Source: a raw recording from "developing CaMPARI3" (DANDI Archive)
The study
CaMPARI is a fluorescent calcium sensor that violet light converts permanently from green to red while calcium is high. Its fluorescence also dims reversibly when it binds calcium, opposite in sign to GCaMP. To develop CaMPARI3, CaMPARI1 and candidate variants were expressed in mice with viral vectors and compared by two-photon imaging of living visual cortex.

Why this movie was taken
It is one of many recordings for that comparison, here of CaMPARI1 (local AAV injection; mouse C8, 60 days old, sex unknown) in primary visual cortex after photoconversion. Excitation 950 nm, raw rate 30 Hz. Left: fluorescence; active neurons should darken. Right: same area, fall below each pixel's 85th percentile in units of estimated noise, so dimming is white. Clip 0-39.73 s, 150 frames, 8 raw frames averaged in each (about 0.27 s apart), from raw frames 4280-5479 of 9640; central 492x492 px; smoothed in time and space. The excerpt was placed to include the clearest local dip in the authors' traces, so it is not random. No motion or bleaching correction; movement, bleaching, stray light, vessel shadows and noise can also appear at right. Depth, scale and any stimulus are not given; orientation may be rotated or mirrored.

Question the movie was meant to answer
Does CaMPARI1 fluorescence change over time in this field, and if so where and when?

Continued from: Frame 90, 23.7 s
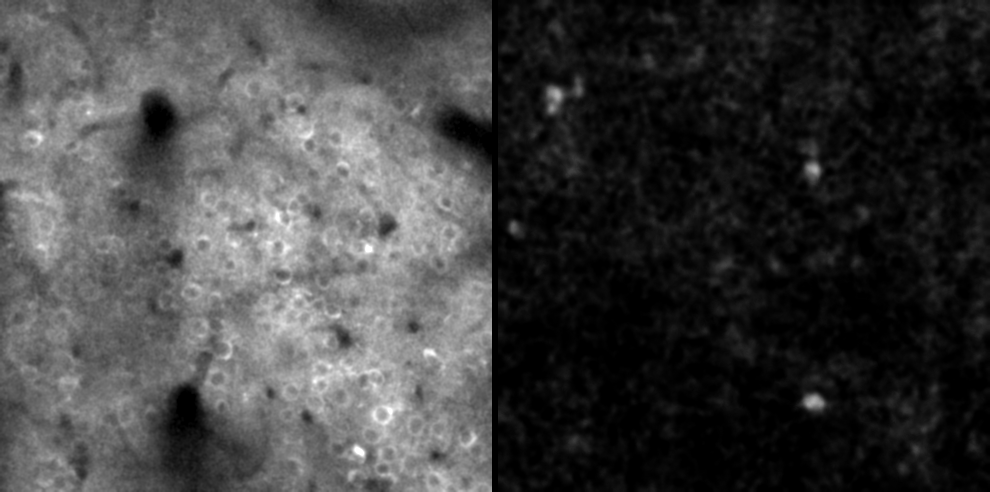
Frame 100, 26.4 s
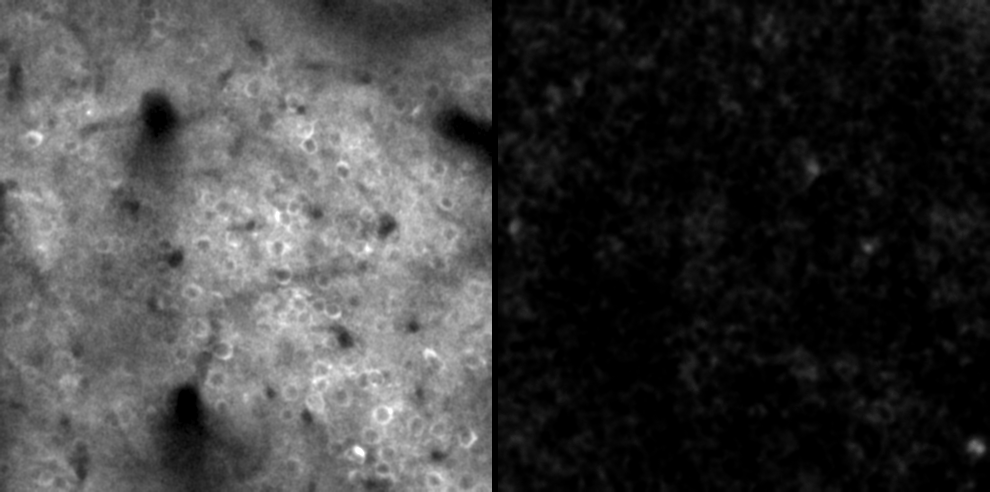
Calcium is now being cleared from most of the active neurons, while one new cell takes it up. The lower-field neuron completes its transient: it is 11% below its bright level at 24.5 s, 9% at 25.1 s and level with its surroundings by 26.4 s. Its recovery follows a time constant of about two seconds, consistent with extrusion after a dense burst, though late spikes would lengthen it, as would CaMPARI1's known slow release of calcium (PMC6202339).

The long-dimmed upper neuron and the patch beyond the vessel-like gap outlast it. The upper neuron is still 18% below its bright level at 25.1 s and 13% at 26.4 s, while the patch has fallen to about 8%. Their firing probably ended later. Background haze also lessens late, so a shared change may add to their recovery.

Near the lower right edge, a compact spot beside a bright ring-like cell is 10% down by 25.1 s, 12% by 25.6 s and still so at 26.4 s. It strengthens while others recover, favouring local calcium entry.

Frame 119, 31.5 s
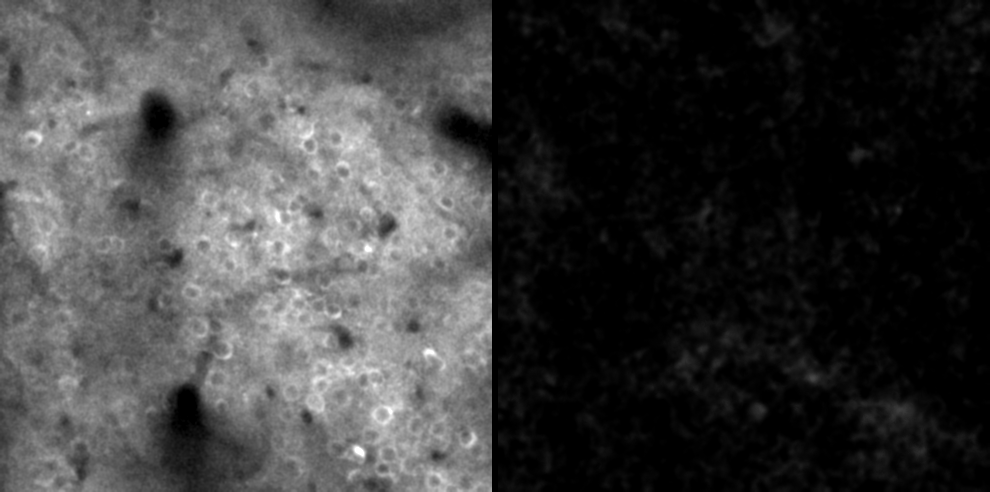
A single neuron on the right produces a brief, strong calcium transient while the rest of the population quietens. It is the cell whose compact spot dimmed weakly at about 6 s: now its soma falls from 8% below its bright level at 26.4 s to 20% at 27.2 s, is 15% below at 28.0 s and 5% by 29.3-29.9 s. Spikes probably admitted calcium within about a second, then extrusion and release by CaMPARI1 took one to two seconds. The fast rise against quiet surroundings argues against a shared change. A fainter soma-sized spot below it appears by 27.2 s and fades by 28.8 s, perhaps a weakly active neighbour.

The long-dimmed upper neuron returns fully to its bright level by 29.3 s, as the field brightens too. The cell near the lower right edge recovers from 27.2 s, which supports a calcium transient there. A lower-field soma stays weakly dimmed from 27.2 s, fluctuating, so low-rate firing is possible but unproven.

From 29.9 to 31.5 s, diffuse dimming spreads across the lower right tissue without cell outlines, suggesting neuropil activity or a slight focus or light change.

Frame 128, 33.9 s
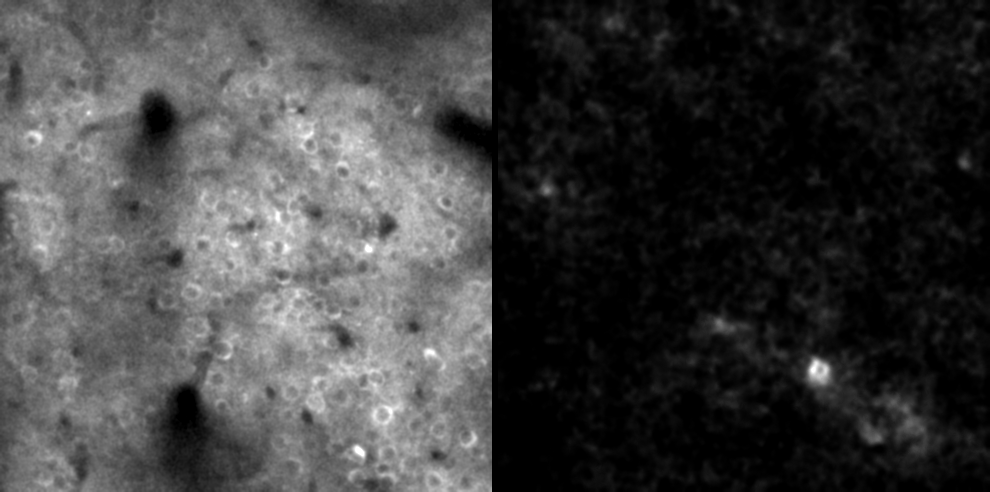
A lower-field neuron right of centre undergoes a fast, strong calcium rise. Its soma is only a faint ring at 33.1 s, 15% below its bright level by 33.6 s and 18% at 33.9 s, so a dense burst of spikes has probably admitted calcium much faster than it can be extruded. The dimming forms a ring around a dark centre, as expected if CaMPARI1 binds calcium in the cytoplasm while the nucleus holds little sensor.

Just before, a ring-like cell above it made a weaker transient: dimmed by 32.0 s, clearest around 32.3-32.5 s and about half recovered by 33.6 s, perhaps after only a few spikes. The lower-field soma weakly dimmed since about 27 s also eases.

Two neurons that fired at about 10 s dim again. The lower-central one lies within an elongated patch left of the strong neuron and is 11% down by 33.6 s, and the one near the right edge follows. The diffuse lower-right dimming sharpens into soma-sized patches by 33.9 s, suggesting local calcium rises within active neuropil. Haze also returns field-wide from 33.6 s, however, so the weakest of these, and a faint spot near the opposite edge, remain uncertain.

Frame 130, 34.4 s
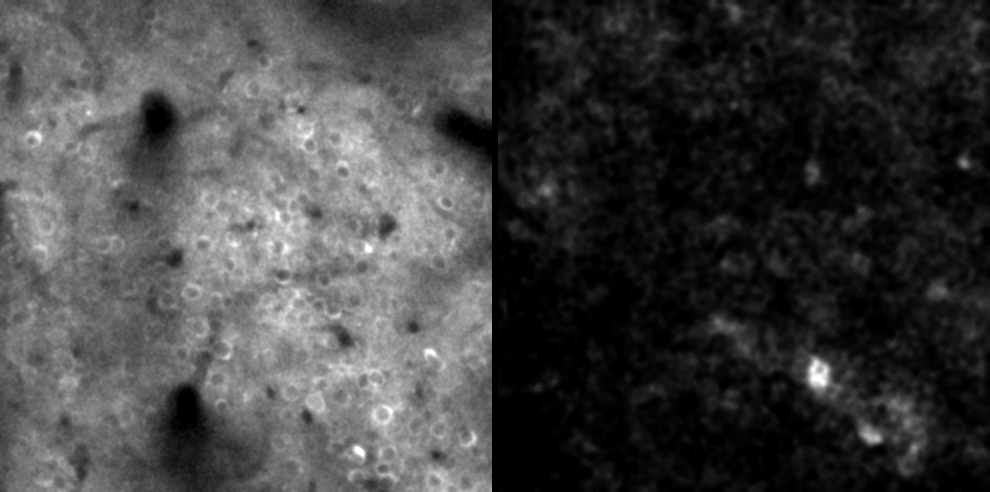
The lower-field neuron right of centre keeps its calcium load, and a second neuron pressed against its lower side is filling. The first stays near its strongest dimming from 33.9 to 34.4 s, probably because continued spiking balances extrusion, although slow release by CaMPARI1 could hold it too. The second has its own ring and dark nucleus in the fluorescence, and falls from 15% to 19% below its bright level, so the dimming becomes two stacked rings. The close timing could mean shared input, but the two rings nearly touch, so some blurring between them is possible.

A soma toward the lower right edge also dims steadily and stands out by 34.4 s, while the diffuse patches beside it change less, favouring calcium entry into that cell. In the upper tissue, the long-dimmed neuron is firing again, probably: a small spot at its site emerges by 34.1 s and is clearer by 34.4 s, with a faint thread above it. The right-edge cell and a spot on the right also strengthen. Haze rises across much of the field, however, so shared neuropil activity, blood volume, focus or light may contribute to these weaker changes.

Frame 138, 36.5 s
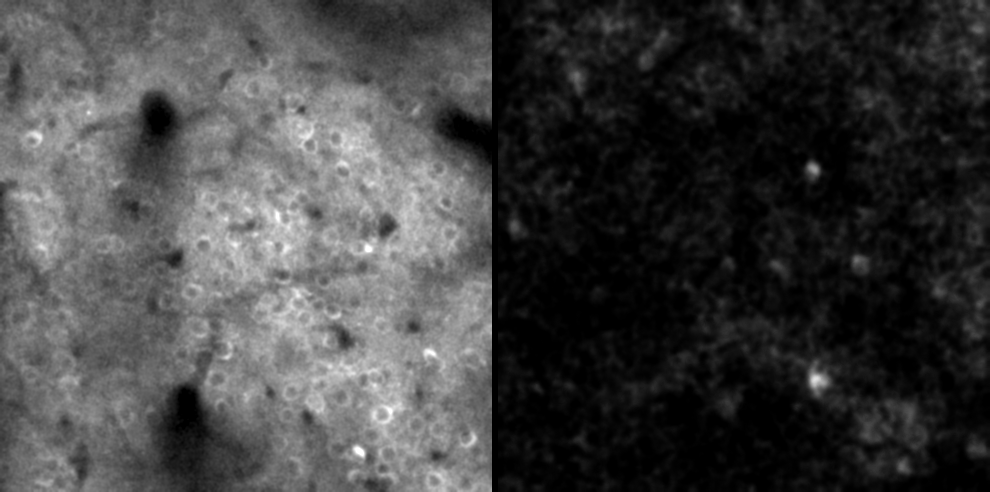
The strongly loaded lower-field neuron begins to clear its calcium before the neighbour just below it. The upper cell's ring brightens from about 34.4 s and is back to 9% below its bright level by 36.5 s, while the lower ring stays down, easing only from 19% to 16%. Their different time courses are those of two cells: the lower one probably kept firing longer or clears calcium more slowly.

The soma toward the lower right edge recovers steadily from 35.2 s and melts into diffuse dimming by 36.3 s, so its burst has probably ended. The elongated patch left of the strong neuron fades too.

Against this trend, the long-dimmed upper neuron falls to about 21% below its bright level by 35.2 s and eases little, favouring renewed calcium entry there, but its thread is lost, so the dendrite remains unproven. The ring-like cell on the right that deepened at 10-13 s becomes clear again by 35.2 s and also persists as the haze around it thins, probably a modest calcium rise. These two cells again dim together.

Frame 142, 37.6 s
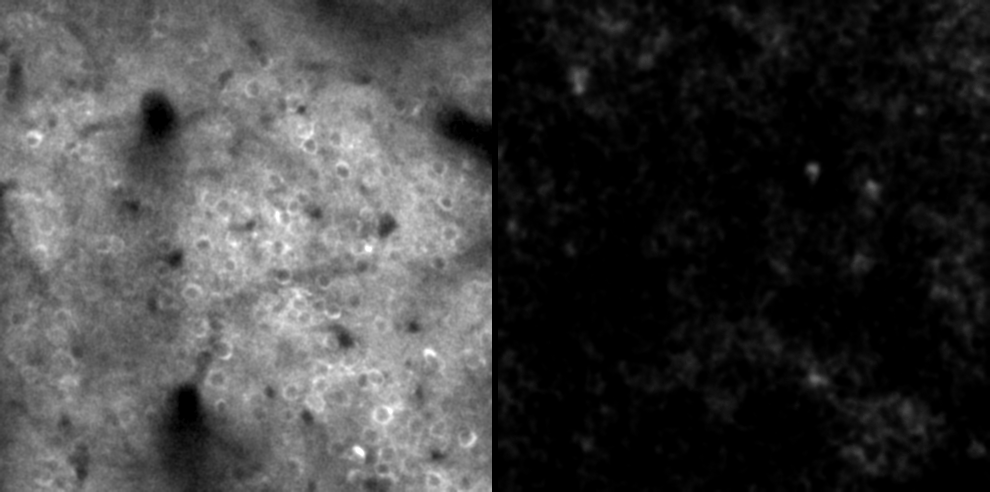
The lower of the two adjoining lower-field neurons is now clearing its calcium. Its dimming weakens from about 15% at 36.8 s to 9% at 37.6 s, more than two seconds after its upper neighbour began to recover. Firing has probably stopped, so extrusion is overtaking entry and CaMPARI1 is brightening as it unbinds.

The ring-like cell on the right also fades, and the long-dimmed upper neuron eases with it, though still about 14% down at 37.6 s. Haze thins across the field at the same time, so a shared change in neuropil, blood volume, focus or light probably contributes to these recoveries.

Against that trend, the neuron beside the long-dimmed one, which made the transient at about 2 s, dims again: it is 6% below its bright level at 37.0 s, 9% at 37.3 s and 12% at 37.6 s, probably the start of another burst. A faint patch beyond the upper vessel-like gap also persists while its surroundings quieten, favouring a modest local rise there, close to the crescent-shaped patch of 10-14 s.

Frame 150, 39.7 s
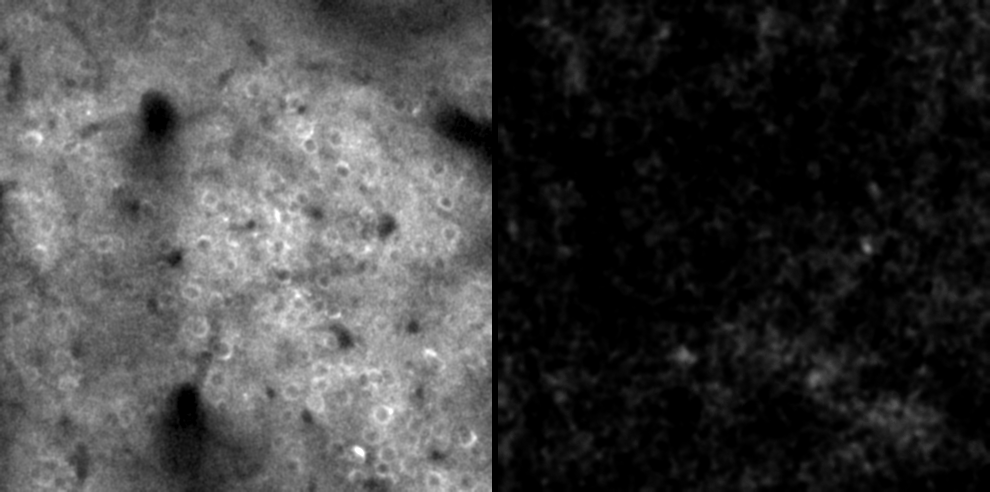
The neuron that loaded calcium again from 37.3 s makes a brief, modest transient. It is deepest at about 38.1 s, 14% below its bright level, and back to 8% by 39.2 s, where it stays, so its recovery is incomplete when the clip ends. It brightens while its surroundings hold steady, so a shared change is unlikely to explain that. The long-dimmed upper neuron clears over the same time, to about 7% by 38.7 s, and the ring-like cell on the right fades with it until then, as expected once extrusion outpaces entry.

From 39.2 s the neuron on the right that fired at 27 s dims again, to 11% below its bright level at the last frame, and a lower-central patch, faint from about 38.4 s, becomes clear. Both may be new calcium rises, but the clip ends before any recovery could test this.

The lower of the two adjoining neurons returns close to its level before the burst by 38.4 s, then dims slightly as diffuse dimming spreads through the lower right, probably neuropil activity, focus or light.

Across the clip, CaMPARI1 does change: individual neurons dim and recover over about two to several seconds at staggered times, several more than once, over a slow, ambiguous field-wide fluctuation of a few percent.

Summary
CaMPARI1-labelled neurons in this patch of visual cortex take up calcium in two patterns. Spiking probably opens voltage-gated channels; the entering calcium binds the sensor and dims it, then pumps and exchangers lower calcium and the sensor brightens. Some neurons make brief transients at their own times, falling by roughly 14-27% of recorded brightness: one in the upper tissue (0.8-3.7 s, again from 37 s), one in the lower right (5.9-11.5 s), a lower-central cell (8.8-13 s, again near 34 s), a lower-field cell (20.8-26.4 s), one on the right (weakly at 6 s, strongly at 26.4-29.9 s, rising again at the end), and two adjoining lower-field somata (33.1-38 s). Others, led by one upper neuron, dim for many seconds and do so repeatedly, at the start and around 13, 23 and 35 s, as the whole field falls by a few percent. Nearly all cells are bright at 17.6-18.7 s. Spiking itself was not recorded.

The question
Yes, CaMPARI1 fluorescence changes over time, and the movie answers this clearly for its strongest cells. The upper neuron is 28% below its bright level at 12.8 s, back at 18.7 s, and dims again by about 20% at 22.7 and 35.2 s; the lower-field neuron is 22-24% down at 21.6-22.9 s and level with its surroundings by 26.4 s; the right-hand neuron is 20% down at 27.2 s. Full returns argue against bleaching, and the whole field shifts sideways by less than a tenth of a pixel, so in-plane movement is too small to explain them; movement in depth is not excluded. The answer is only partial for faint patches and for the field-wide fluctuation of about 6%. In visual cortex, blood vessels alone can change two-photon fluorescence even of calcium-insensitive GFP, including in single neurons (PMC12119086). That calcium is the cause is therefore very likely for the brief isolated transients, likely but unproven for cells that follow the field. The excerpt was selected for a clear dip, so it does not show typical activity rates.

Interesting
1. The upper neuron dims each time the field does, about five times as far, and a ring-like cell on the right follows it; the briefly active cells do not. These two may be neurons strongly coupled to a slow brain state or shared input. I am confident of the repetition, less so of its cause, since focus could add to it. One vessel-like gap near the field's edge is also slightly wider when the field is dim, which would fit vessel dilation absorbing light. A calcium-insensitive reference fluorophore, with vessel imaging and cell-attached recording, could separate these.

2. Two neurons lying against each other in the lower field load within about half a second of each other, but the upper one recovers from about 34.4 s and the lower only from about 36.8 s. Shared input with different firing durations is plausible. Confidence is high that they are two somata, low on why they differ; simultaneous spike recording would tell.

3. Recovery speed differs between cells: time constants are about one second in the right-hand and lower-central neurons, two in the lower-field neuron and over three in the lower-right one. CaMPARI1 releases calcium slowly (PMC6202339), but if the sensor behaves alike in all these cells, the slowest recoveries probably reflect lingering calcium or firing. Confidence is moderate, with one event fitted per cell; repeated evoked bursts of known spike number would test it.

